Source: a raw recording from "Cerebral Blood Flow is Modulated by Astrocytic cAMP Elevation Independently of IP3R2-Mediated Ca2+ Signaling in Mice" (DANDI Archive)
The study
The authors ask whether a rise in astrocyte cAMP, made with the blue-light-driven enzyme bPAC, changes brain vessel diameter in mice, and whether that needs calcium release through IP3R2. Control mice, IP3R2 knockouts, startle and whisker stimulation serve as comparisons.

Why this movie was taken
It is one of several whisker-stimulation comparison recordings, not chosen for what it shows. A control-group C57BL/6J mouse (female, 12 weeks, ketamine-xylazine anaesthesia) receives 2 min of whisker stimulation; its start time is not stored. Somatosensory cortex is seen from above with a one-photon macroscope, mostly through thinned skull in this study. Albumin-mScarlet labels plasma, so surface vessels are bright. Left: fluorescence. Right: smoothed change from the first 20 s, -5% (black) to +5% (white); mid-grey is no change. Bright lines along both walls mean widening, dark lines narrowing, one of each movement. Clip 0 to 318 s, 160 frames, each averaging 10 raw frames (about 2 s). Scale not recorded. Small sideways shifts were corrected and broad brightness changes divided out; slow, even vessel brightening can come from background bleaching. No depth information; orientation may be rotated or mirrored.

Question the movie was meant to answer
Do surface vessels change in diameter or brightness during a recording with 2 min of whisker stimulation, and if so which vessels, when and in which direction?

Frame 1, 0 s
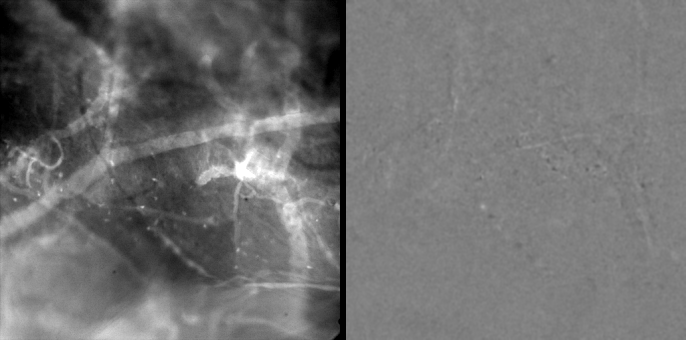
The system is the blood supply at the surface of the somatosensory cortex. Pial arteries feed arterioles that dive into the tissue, and veins drain it. Albumin-mScarlet stays in the plasma, so each vessel's lumen glows: one broad trunk crosses the field, with finer branches on either side. The coiled loops at one edge and the intense knot beside the trunk may belong to the dura or skull rather than the brain. Without flow direction or a wall marker, arteries and veins cannot be told apart with confidence.

In other work, whisker input activates cortical neurons, which, with astrocytes and endothelium, signal arterial smooth muscle to relax; arteries widen within seconds and veins change less and later. Here that natural drive serves as a comparison for astrocyte cAMP. Ketamine-xylazine need not abolish it: in mouse fMRI the cortical response under this anaesthetic was strong, but rose and recovered slowly (PMC8222234).

At present the vessels sit near their baseline calibre, as expected since this frame belongs to the reference period. The change map is almost uniformly neutral, with only faint, thin lines along part of the trunk and a few narrower vessels. These probably reflect small spontaneous fluctuations in tone or residual brain movement; the isolated spots do not follow vessel walls and say nothing about diameter.

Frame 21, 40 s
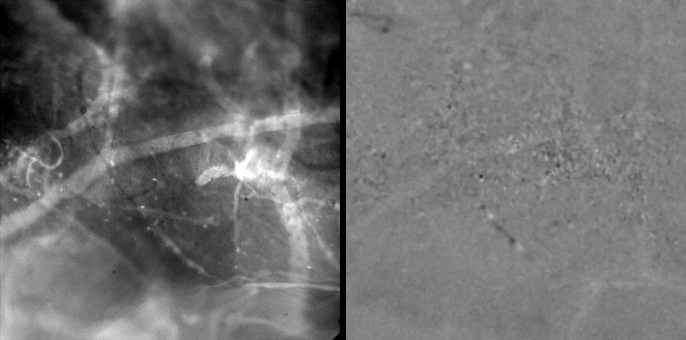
The pial vessels hold their calibre over these 40 s: neither the trunk nor its main branches develop a lasting pair of wall lines, and the faint lines seen at times flip sign or fade. These are probably small spontaneous swings in arterial tone of about 1%. Either stimulation has not begun, or no response is detectable yet.

The clearest activity is inside one thin, beaded vessel below the trunk. Red cells exclude labelled albumin, so packed cells look dark and plasma gaps bright. The train of gaps jerks once at 8 s and recovers at once; then from about 22 to 36 s it slides a little way away from the trunk. The shortest plasma plug, at the end nearest the trunk, joins in slightly. Segments that keep their identity while moving point to a column of cells and plasma that is barely flowing and can go backward, rather than to focal changes in calibre. One isolated spot in the first note probably belongs to this vessel.

The fine grain growing around the bright knot follows no walls and probably reflects slight tissue shift. The trunk's lower limb and a thin distant branch brighten faintly by 40 s; without edge changes, this could be background bleaching.

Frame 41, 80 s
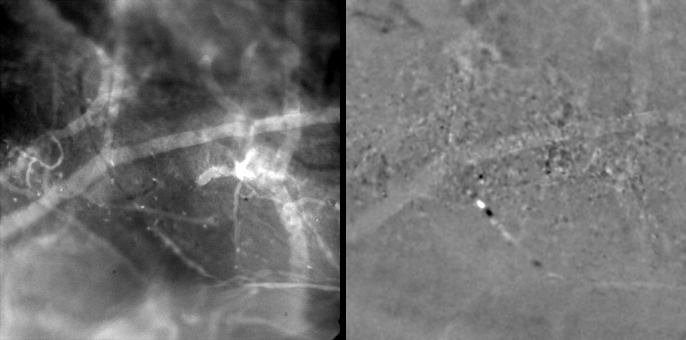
The pial arteries widen abruptly at about 66 s. Within a single 2 s frame, lines of gained plasma signal appear along both walls of the trunk for most of its length and along both walls of the branch joining it from above. The widening is small, about 1 to 3% in the trunk and 5 to 7% in the branch; it is strongest at about 68 to 76 s and already relaxing by 80 s. A tissue shift cannot brighten opposite walls together, so arterial smooth muscle has probably relaxed, and the speed suggests that trunk and branch are arteries. Whisker drive is the likely cause: its onset is not stored, but arteries in four other control recordings widen at the same time. In awake mice, such dilation spreads back from arterioles to pial arteries (PMC7481125). The vessel cluster beyond the branch brightens too, but with dark patches beside it, so displacement contributes there.

The trunk's lumen, in contrast, brightens steadily from before the step, as expected from a fading background.

In the beaded vessel, motion reverses at about 46 to 50 s, before the arteries widen. The plasma plug nearest the trunk now creeps toward it, and the dark segment behind is the stretch it has just left, refilled with red cells.

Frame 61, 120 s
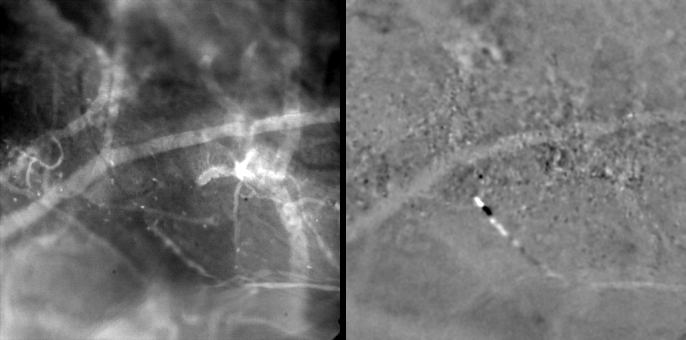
The arterial dilation fades unevenly. The trunk loses most of its extra width by about 110 s, whereas the branch joining it from above still holds about half of its peak gain, near 3 to 4%, at 120 s. An early peak followed by a lower plateau is the usual arterial course under anaesthesia during sustained stimulation (PMC9780254), and the longer response of the smaller vessel could mean that it lies nearer the activated tissue. The stimulus is probably still on, though nothing here reports it.

The trunk's lumen keeps brightening across its full width at the steady rate seen before the dilation. Background bleaching explains this ramp better than a held distension. The thin distant branch rises in the same gradual way.

In the beaded vessel, the plasma plug nearest the trunk creeps on by about a quarter of a trunk width. The packed red cells behind it lengthen as it leaves, and the plasma-rich stretch beyond strengthens steadily from about 86 s. Farther along, a dark segment sits still until about 114 s, then fades and spreads as small beads appear beside it by 120 s. The column is moving, but extremely slowly, with no evident link to the arteries.

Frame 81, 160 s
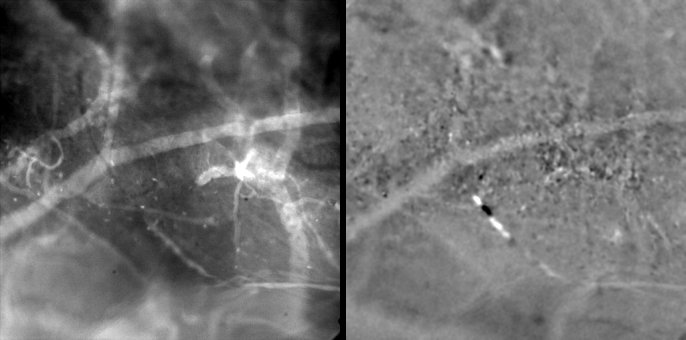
The arteries hold a plateau. The branch joining the trunk from above stays about 2 to 5% wider than at the start, while the trunk lies close to its starting calibre, so the remaining dilation is concentrated in the smaller vessel. No sharp recovery occurs in this interval, which fits a stimulus that is still running.

The trunk's lumen and the blurred vessels below it continue their slow, even brightening, which favours background bleaching. The thin distant branch does not follow: it peaks near 135 s and then slips back slightly by 160 s. Either small changes in its plasma content or tissue movement could do that.

In the beaded vessel, red cells and plasma redistribute again. The faint dark segment farthest from the trunk is still there at 126 s and clears by 134 s, while plasma-rich beads nearer the trunk merge into one bright stretch by 140 s. A small dark segment then persists at that stretch's far end. The plug nearest the trunk keeps creeping toward it, leaving a longer dark gap of packed red cells behind. This fits very slow flow through a crowded vessel, not a complete stall.

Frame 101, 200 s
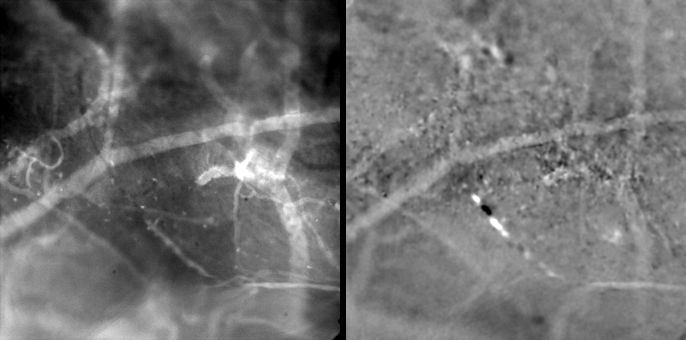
The pial arteries narrow at about 186 to 190 s. Dark lines appear together along both walls of the trunk and along the branch joining it from above, and two finer vessels beside them darken too. The branch gives up about 3% of its width and the trunk about 1%, leaving the trunk slightly below its starting calibre. Because the lines lie on both sides, arterial tone has probably returned rather than the tissue having shifted. The narrowing follows the widening by about 120 s, the length of the whisker stimulus, so it probably marks the end of that drive; three of four other control recordings narrow at the same time.

A second broad vessel now gains plasma signal. The one crossing the trunk near the bright knot brightens across its full width from about 165 to 180 s, on both sides of the crossing. It had shown no clear wall response when the trunk widened, so it is probably a vein or a dural vessel; slow filling, a lower red-cell fraction or bleaching could each contribute.

In the beaded vessel, the plug nearest the trunk takes a larger step toward it by 200 s. A new plasma front starts to enter the far end of the dark gap, so the column is still advancing.

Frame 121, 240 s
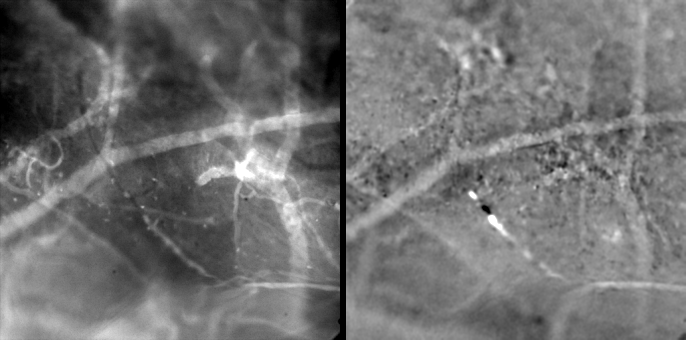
The arteries stay near or below their starting calibre after the narrowing near 190 s. The trunk and the branch joining it re-widen a little at about 204 to 216 s, by less than 1% in most of the trunk and up to 2% in the branch, and then drift narrower again by 240 s. Such a small swing probably reflects spontaneous arterial tone settling after the stimulus.

The dark line along the trunk's wall facing the bright knot persists. In the stretches nearest the knot both walls have moved inward, unequally, so slight narrowing combined with tissue shift explains it better than shift alone; the dimming surroundings may exaggerate it.

Plasma signal inside the trunk continues its even rise while calibre falls, so the brightness does not report distension here and probably follows the fading background. The second broad vessel gains further, and the thin distant branch also rises.

In the beaded vessel, the plug nearest the trunk creeps on toward it. The plasma front behind forms a bright segment that pushes into the dark gap, while the stretch beyond alternately divides into beads and merges. Red cells and plasma are moving through in slow succession.

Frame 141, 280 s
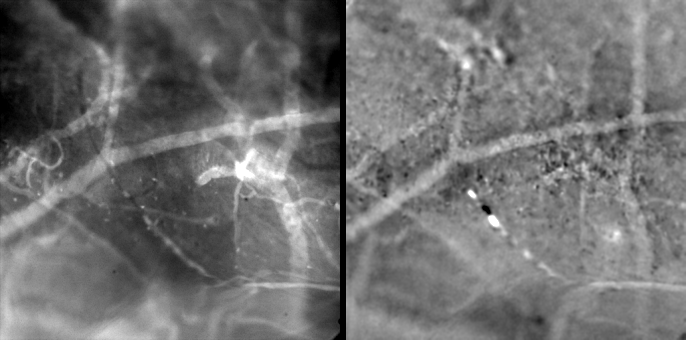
The arteries make another brief swing in tone. Near 268 to 274 s the branch joining the trunk widens by about 4% and the trunk by about 1 to 2% along much of its length, and both subside by 280 s. The trunk's dark edge facing the bright knot fades as this happens. If the stimulus ended near 186 s, this is spontaneous vasomotion, slower and weaker than the abrupt widening at 66 s.

Plasma signal in the trunk, the second broad vessel and the thin distant branch stays raised to 280 s. A few fine vessels also brighten slightly: the narrow one descending from the knot and a side branch beyond the second broad vessel become easier to see from about 266 s. A late, gradual rise in several unconnected vessels probably reflects background bleaching, though a falling red-cell fraction remains possible.

In the beaded vessel, the plasma-rich stretch shortens to a compact segment by 254 s, and separate beads remain farther along. The plug nearest the trunk almost pauses, moving only slightly closer to it, while packed red cells still fill the shrinking gap behind. The column has slowed to near standstill.

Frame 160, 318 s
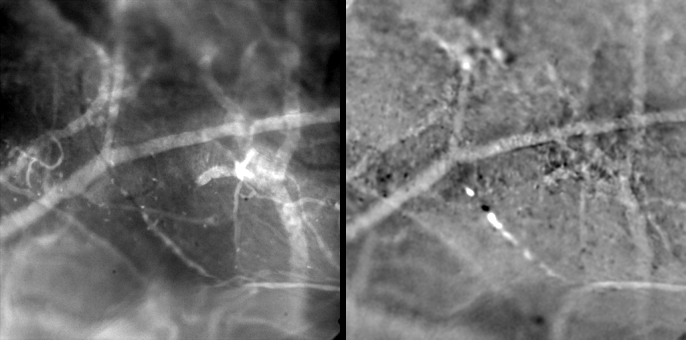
The arteries end the recording in slow vasomotion. The trunk and the branch joining it widen slightly around 304 to 310 s, then narrow by about 1 to 2% at 314 to 318 s, with dark lines on both walls in the trunk's middle and far stretches. The dark edge that sharpens beside the knot therefore belongs partly to this narrowing, although tissue shift may add to it. The trunk finishes near or slightly below its starting calibre, so the dilation that began at 66 s has not lasted.

Plasma signal in the trunk, second broad vessel and thin distant branch nevertheless stays raised to 318 s. Brightness and calibre have parted company, which points to bleaching of the background, or to a falling red-cell fraction, for the slow rise.

The beaded vessel advances once more. From 286 to 292 s plasma extends from the compact bright segment almost to the next bead, and the plug nearest the trunk steps toward it until about 300 s before settling back slightly. The dark gap between them shortens to a small spot as plasma fills it from behind. The packed column is still inching toward the trunk in steps.

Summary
Pial arteries feed the cortex and veins drain it. In other work, neuronal activity relaxes arterial muscle within seconds, while veins follow later and less. Here albumin-mScarlet reports plasma, so a lumen can brighten through distension, fewer red cells or falling background.

Until about 64 s the main vessels stayed near baseline calibre. At 66 s the trunk and the branch joining it widened together within one 2 s frame, about 1 to 3% in the trunk and 5 to 7% in the branch. The trunk lost most of this by about 110 s; the branch kept roughly half. At 186 to 190 s both narrowed, about 120 s after the widening, and small spontaneous swings followed. These two vessels are therefore probably arteries. Separately, plasma signal rose slowly in most vessels to 318 s; a second broad vessel brightened mainly after about 165 s.

In one thin vessel, packed red cells and plasma gaps moved very slowly. They slid away from the trunk until about 36 s, reversed at 46 to 50 s, then crept toward it. The plasma plug nearest the trunk moved about one and a half trunk widths by 318 s, and the dark segment behind it was the space it vacated.

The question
Yes: surface arteries change diameter. The trunk and its joining branch widen at 66 s, with bright lines on both walls, and narrow at 186 to 190 s, with dark lines on both walls. The 120 s spacing equals the stimulus length. Four other control recordings widen at the same time and three of them clearly narrow at the same time, so whisker drive is the probable cause although its start is not stored. The response is small, early-peaking and longer in the branch. The second broad vessel shows no clear wall response at 66 s. Brightness also rises in the trunk, second broad vessel and thin distant branch without recovering, but this slow rise does not follow calibre and probably comes largely from background bleaching.

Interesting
1. Red cells and plasma creep through the beaded vessel toward the trunk, in steps and with an early reversal. This could mean low driving pressure, partial obstruction or a vessel damaged by surgery. Confidence in the slow movement is high, in its cause low; the reversal precedes the arterial widening, so no link to the stimulus is evident. Labelled red cells and fast line scans would test it, with repeats without stimulation.

2. The joining branch widens proportionally more than the trunk and stays wide longer. It may lie nearer the activated cortex, or smaller arteries may respond more. Confidence is moderate, because changes are well below one camera pixel and background fading affects the wall measure. Two-photon diameter scans at several branch orders, with recorded stimulus timing, would test it.

3. The trunk peaks within about 10 s and sinks back while the stimulus probably continues, then falls slightly below its starting calibre. Neuronal adaptation, a fading early dilator signal or returning muscle tone could explain this. Confidence is low to moderate in one recording. Recording neuronal activity and smooth-muscle calcium together during 2 min stimulation would separate these.

